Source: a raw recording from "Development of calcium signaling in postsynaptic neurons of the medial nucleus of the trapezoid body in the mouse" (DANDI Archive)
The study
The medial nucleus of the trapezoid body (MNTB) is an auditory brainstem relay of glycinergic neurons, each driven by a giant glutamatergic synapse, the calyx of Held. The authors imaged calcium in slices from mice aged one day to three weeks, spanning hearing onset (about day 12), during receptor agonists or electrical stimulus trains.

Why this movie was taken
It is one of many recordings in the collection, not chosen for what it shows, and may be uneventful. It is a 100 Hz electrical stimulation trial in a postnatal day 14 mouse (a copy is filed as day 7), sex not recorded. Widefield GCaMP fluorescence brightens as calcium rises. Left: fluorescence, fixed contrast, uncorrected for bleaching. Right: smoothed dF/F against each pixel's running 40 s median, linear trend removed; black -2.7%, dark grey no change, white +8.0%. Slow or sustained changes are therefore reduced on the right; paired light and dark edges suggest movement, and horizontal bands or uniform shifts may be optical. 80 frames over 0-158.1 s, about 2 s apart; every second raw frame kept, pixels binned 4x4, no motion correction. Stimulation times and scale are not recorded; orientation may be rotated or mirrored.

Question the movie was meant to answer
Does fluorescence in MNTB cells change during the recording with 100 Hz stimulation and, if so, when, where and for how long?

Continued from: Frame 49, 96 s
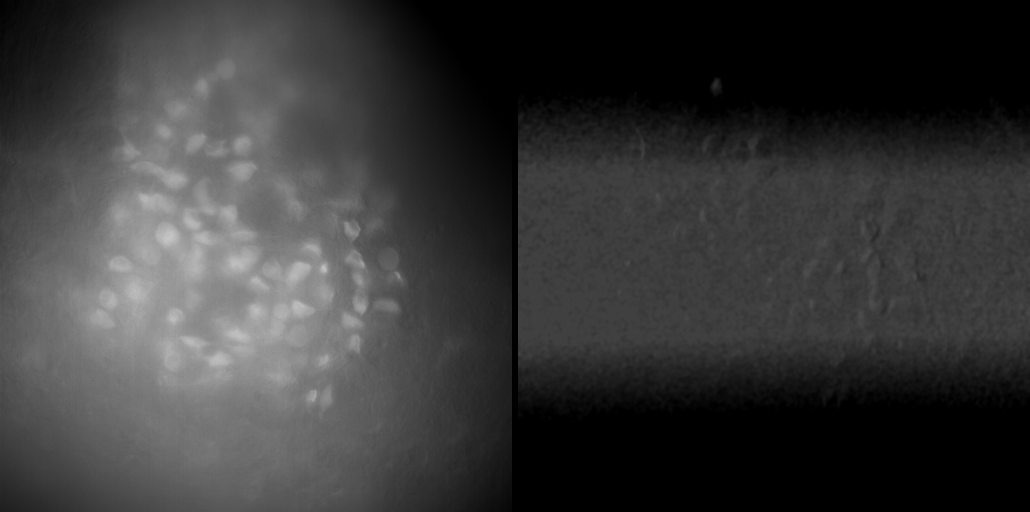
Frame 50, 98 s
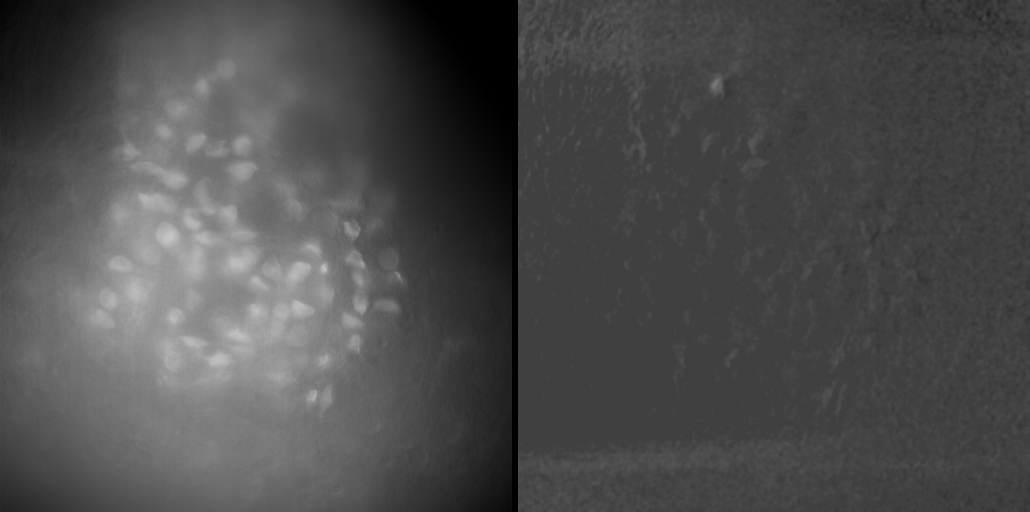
The soma at the upper end of the nucleus still holds its calcium rise at 98 s, now filled for about 10 s. The tissue around it has recovered from deep dimming to near baseline within 2 s, yet the cell remains a compact pale body, and its raw excess over its neighbours is still nearly nine tenths of the 92 s peak. Its contrast therefore does not depend on the dark band. GCaMP decay after one brief burst should be well advanced by now, so continuing entry or release, or slow clearance, is more likely than one short spike train. A faint shadow along one flank suggests a little movement as well.

The other MNTB neurons show no comparable rise. Two cells lower in the same end and a pair at the lower margin carry faint pale streaks, too weak and edge-like to call responses. Much of the nucleus is unnaturally flat, probably because this frame equals its own running median, so small responses there could be erased. Nothing yet links the single cell to the stimulus.

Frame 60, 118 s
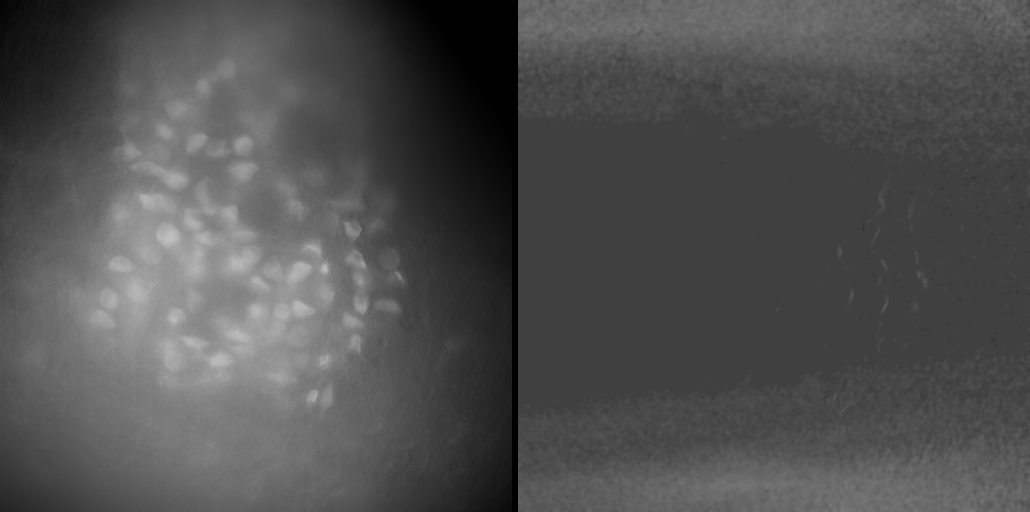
The responding cell at the upper end of the nucleus is clearing its calcium slowly, and only in part. It looks lost in dF/F by 102 s, but its raw brightness against the tissue beside it still holds about three quarters of the rise then, falls to a little under 60% by 108 s and stays at that level to 118 s. Entry or release has probably weakened, while extrusion is slow or some entry continues; a plateau could also include a small lasting focus change. The dark spot at its site at 108-112 s, weaker at 114 s, is therefore not calcium below rest. It appears because the running median has been lifted by the cell's own peak, which makes a partly raised soma look dark.

The other MNTB neurons show no filled rise. Dark rims along the focused column from 102 s, when the slice jumps sideways, fade by 114 s and give way to faint light slivers at 118 s, as the running baseline catches up with the new position. From 108 s much of the nucleus is flat, probably because steadily drifting brightness tracks its own median, so weak responses could be erased. The outer bands still reverse across cell-free tissue, which remains optical.

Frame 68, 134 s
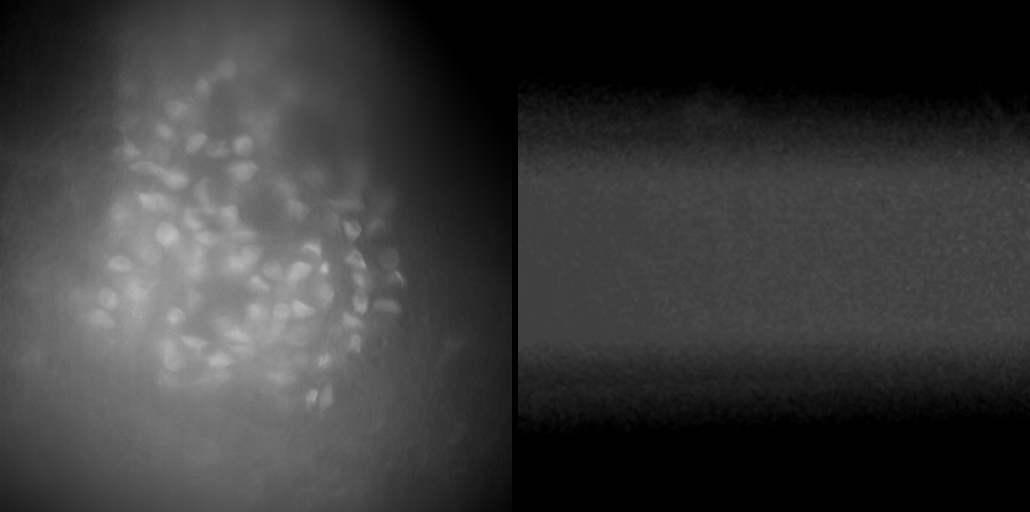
Most MNTB neurons remain without a sizeable calcium response. At 124 s and 134 s much of the nucleus shows ordinary fine noise instead of the erased flatness at 118 s, and raw soma brightness against surrounding tissue is steady too, so their silence is better supported here. The cell at the upper end that responded earlier still holds somewhat more than half of its rise.

Two weak, diffuse patches near the upper end of the nucleus are possible local calcium rises. One grows from about 122 s beside the dim cell-free area and reaches about 1% by 128-130 s. It spans about two somata, and although it fades from dF/F by 132 s its raw excess is still there at 134 s. A second appears at 132-134 s among the uppermost somata, at the place where the diffuse patch of 66-70 s lay. Both are wider than one soma, so astrocytes, neuropil or blurred deep cells are likelier sources than a focused principal neuron. The return at one site makes local activity there somewhat more plausible, but refocusing remains possible, and a glial signal spreading from one patch to the other is only a guess.

The focused column's light slivers turn into faint dark rims by 126 s and then fade, as slippage would produce. Deep dimming of the outer bands at 128 s and 134 s still looks optical.

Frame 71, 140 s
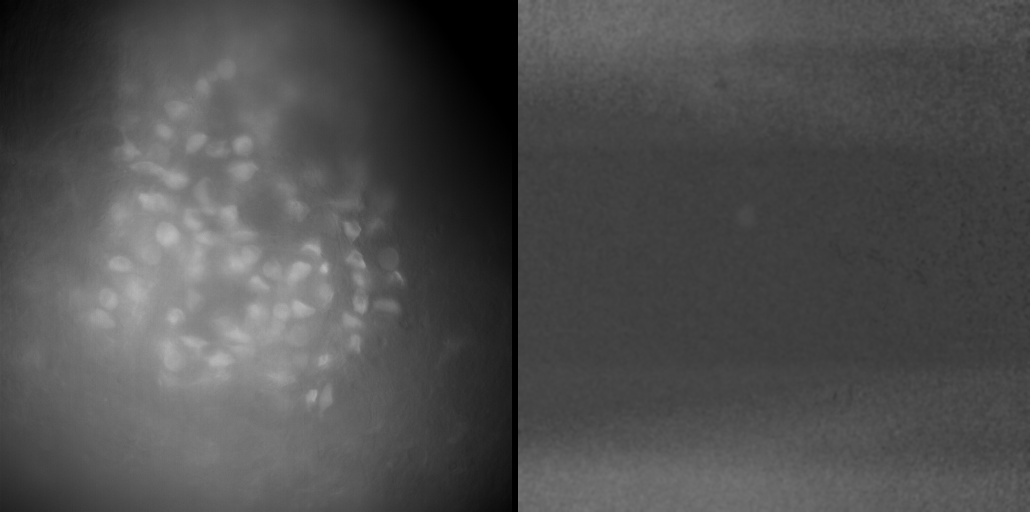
One MNTB neuron in the upper-middle of the nucleus may be starting a calcium rise at 140 s. A faint, filled, soma-sized patch appears over a visible cell body beside the dark gap, with no paired dark edge and no trace in dF/F at 138 s; raw fluorescence agrees, the cell gaining nearly 1% over its surroundings since 136 s. The tissue around it is smooth and near baseline, so slippage or band flicker explains it poorly. Because it coincides with a visible soma, a principal neuron is a likelier source than for the diffuse patches at 126-134 s. Spontaneous firing, one recruited calyx or store release are all possible. It is a single weak frame, so it needs to persist.

The other neurons show no filled rise. The faint patch among the uppermost somata lingers at 136 s. The small dark spot at 138-140 s lies beside it, on the cell that responded from 84 s, whose raw brightness has slipped to about half of its rise; slow clearance measured against a higher median is the likeliest reason. The focused column's dark slivers at 138 s weaken by 140 s, as slippage would produce. The outer bands swing from deep dimming to brightening between 136 and 138 s, cell-free tissue included, which remains optical.

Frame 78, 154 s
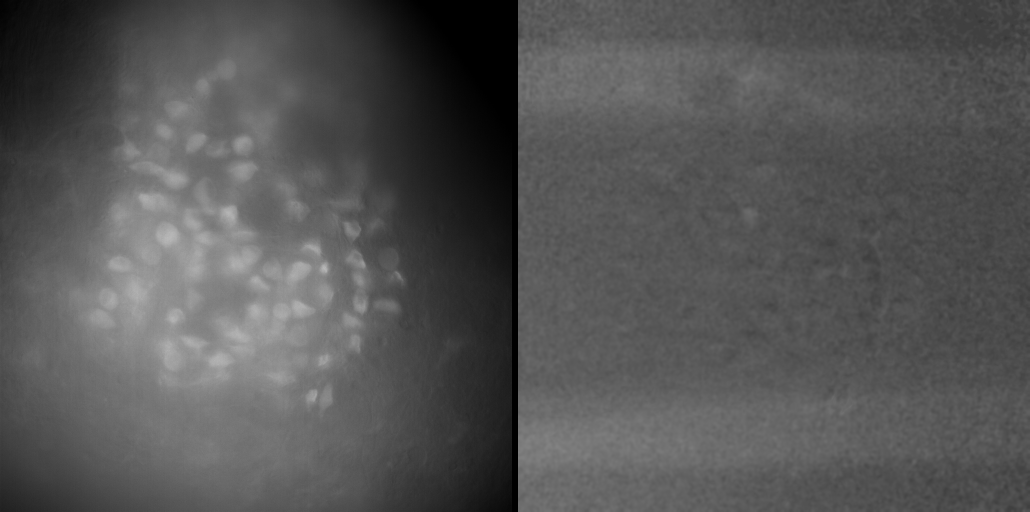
One MNTB soma in the upper-middle of the nucleus, beside the dark gap, undergoes the clearest calcium rise of the recording. The faint patch at 140 s passes the persistence test: against the tissue beside it the cell reaches half its rise at about 144 s and peaks at 150 s, some 5% up. The rise is the size of one soma, without a paired dark edge, while the outer bands flip from light to dark and back and the slice hardly moves, so refocusing or unstable light is unlikely.

The rise takes about 10-12 s, slower than expected if a 100 Hz calyceal train abruptly drove the cell. Prolonged firing or store release, perhaps through metabotropic receptors, fits better, but remains a guess. By 154 s the cell looks faint in dF/F, but its raw brightness still holds more than nine tenths of the rise. The apparent fall is mostly the running median climbing, so clearance has only begun to outpace entry or release.

Neighbouring somata do not fill, so this is not population recruitment. Dark slivers along the focused column at 154 s are probably slight slippage. The light-dark pair at the upper end falls on two separate somata, the dark one being the earlier responder; their raw brightness barely changes, so this too may be a running-median effect.

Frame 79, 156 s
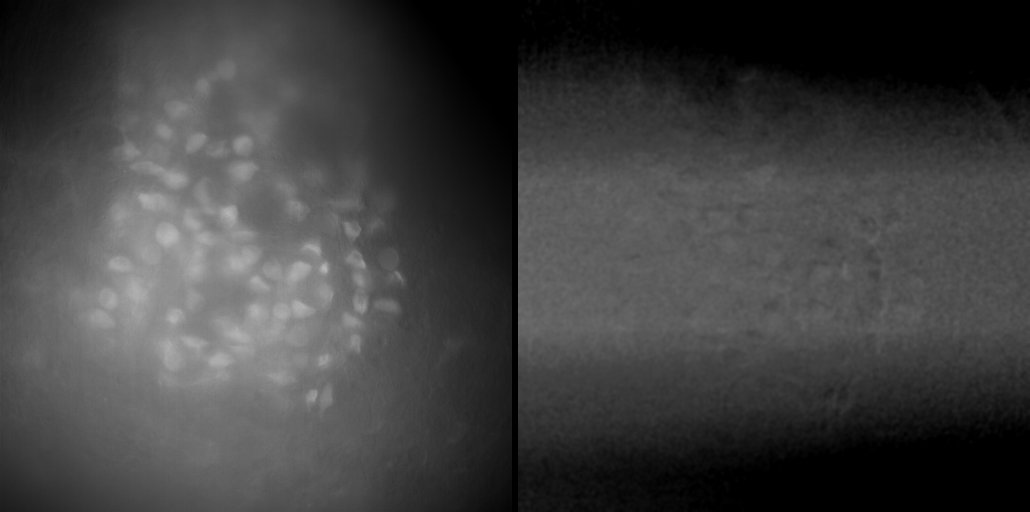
The MNTB neuron beside the dark gap still holds most of its calcium rise. Its body no longer stands out in dF/F at 156 s, but in raw fluorescence it remains brighter than its surroundings by nearly nine tenths of the 150 s peak gain. The cell has now been raised for at least 16 s and has lost only about an eighth of its rise in the 6 s since the peak. It looks level with the tissue because the running median near the end of the recording is filled with its own bright frames. Such a slow fall suggests that entry or release is tailing off gradually, or that extrusion is slow, rather than a prompt return to rest with GCaMP unbinding.

No other soma fills. Fine light and dark rims sharpen together along the focused column, its neighbours and the pair at the lower margin, as expected from further slight slippage. The tissue above and below swings from brightening to deep dimming within 2 s, cell-free areas included, so this is optical rather than calcium clearance, and weak responses there would be hidden.

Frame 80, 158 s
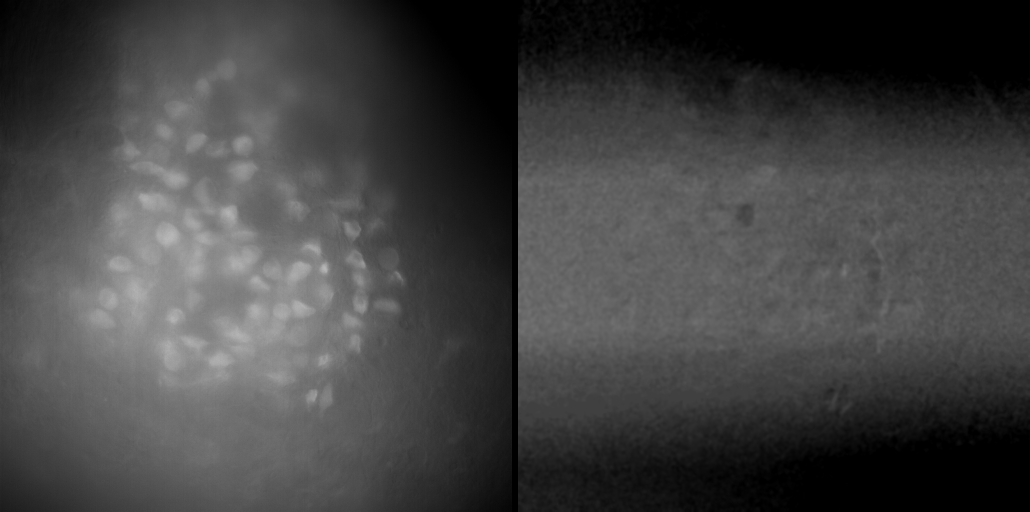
The MNTB neuron beside the dark gap ends the recording with its calcium still raised. Its soma becomes a compact dark spot in dF/F at 158 s, yet its raw brightness against the tissue beside it still holds nearly four fifths of the 150 s peak gain. The spot is dark only because the shortened median window at the end is filled by the cell's own bright frames. The rise has therefore lasted at least 18 s, and its recovery is not seen.

A soma just above carries a faint pale patch, up about 0.4% in raw fluorescence since 150 s, too weak to call. Across the whole recording two somata show separate rises of several percent that build over 8-12 s and fade slowly, the first still holding nearly half of its gain at the end. No population response is attributable to the 100 Hz train: apart from slow drift, no other visible soma changes comparably. Without stimulus times, calyceal failure, weak calcium entry and responses hidden by sampling or optical flicker remain unresolved.

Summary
MNTB principal neurons are normally driven by one calyx of Held each. Glutamate depolarises the soma, calcium enters through receptors and voltage-gated channels, and clearance restores rest.

Here most of about 70 visible somata show no separable calcium response. Rims and paired edges at 10-58 s follow slice movement of about a pixel or less, reversing polarity at 50-54 s. Reversing bands cross cell-free tissue, and the shared raw dimming at 62-64 s scales somata and surroundings alike, so it is probably optical.

Two somata show rises of 4-5% over the tissue beside them. One at the nucleus's upper end starts at 82-84 s, peaks at 92 s, still holds about three quarters of its rise at 102 s and a little under half at 158 s. One beside the dark gap starts at about 138-140 s, peaks at 150 s and still holds nearly four fifths at 158 s. Their early disappearance and later dark spots in dF/F come from the running median, not from recovery. Weaker diffuse patches appear at the upper end at 64-74 s, and again from about 122 s.

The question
Partly answered. Fluorescence changes in two soma-sized cells: one at the upper end from 82-84 s, outlasting 118 s, and one beside the dark gap from about 138-140 s to the end. Each builds over 8-12 s and clears slowly. The diffuse patches, and gains of about 0.5% in two or three somata at 38-48 s, are less certain. No population response is visible. In a day 7 recording of this dataset with stimulus trains, the tissue brightens by about 8-12% within a frame or two at 120 and 180 s and largely fades within 20 s; nothing like that occurs here, and the average soma-to-surround brightness stays within about 0.3%. A response shared equally by somata and neuropil would escape that ratio. Near-flat dF/F at 62 and 118 s is not evidence of rest. Without stimulus times, none of these rises can be assigned to the 100 Hz train. Motion, optical bands and 2 s sampling could hide brief or weak responses.

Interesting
1. The soma beside the dark gap takes 10-12 s to peak and loses only about a fifth of its rise in the next 8 s, while visible neighbours stay silent. This could mean store release, metabotropic signalling, prolonged firing or failing calcium extrusion in one cell. I am confident in the rise, but not in its mechanism. Cell-attached recording with imaging, then mGluR block or store depletion, would separate these.

2. The upper-end cell clears in two stages: it loses about 40% of its rise by 108 s, then stays near that level for at least 20 s. A lasting calcium load would suggest slow extrusion or continuing entry. Confidence in slow clearance is moderate, because small focus changes could add to the plateau. Motion-corrected, full-rate imaging with a longer follow-up, and comparison with unstimulated trials, would test it.

3. The diffuse patch of 64-74 s lies just over one cell diameter from the upper-end cell, and a diffuse patch returns at that place at 132-136 s, after another about two somata wide grows nearby from 122 s. They could be astrocytes, neuropil or deep neurons, and their clustering may simply reflect easier detection where haze is lower. Confidence is low. Two-photon imaging with a glial marker, after confirming which cells express GCaMP, would identify the source.

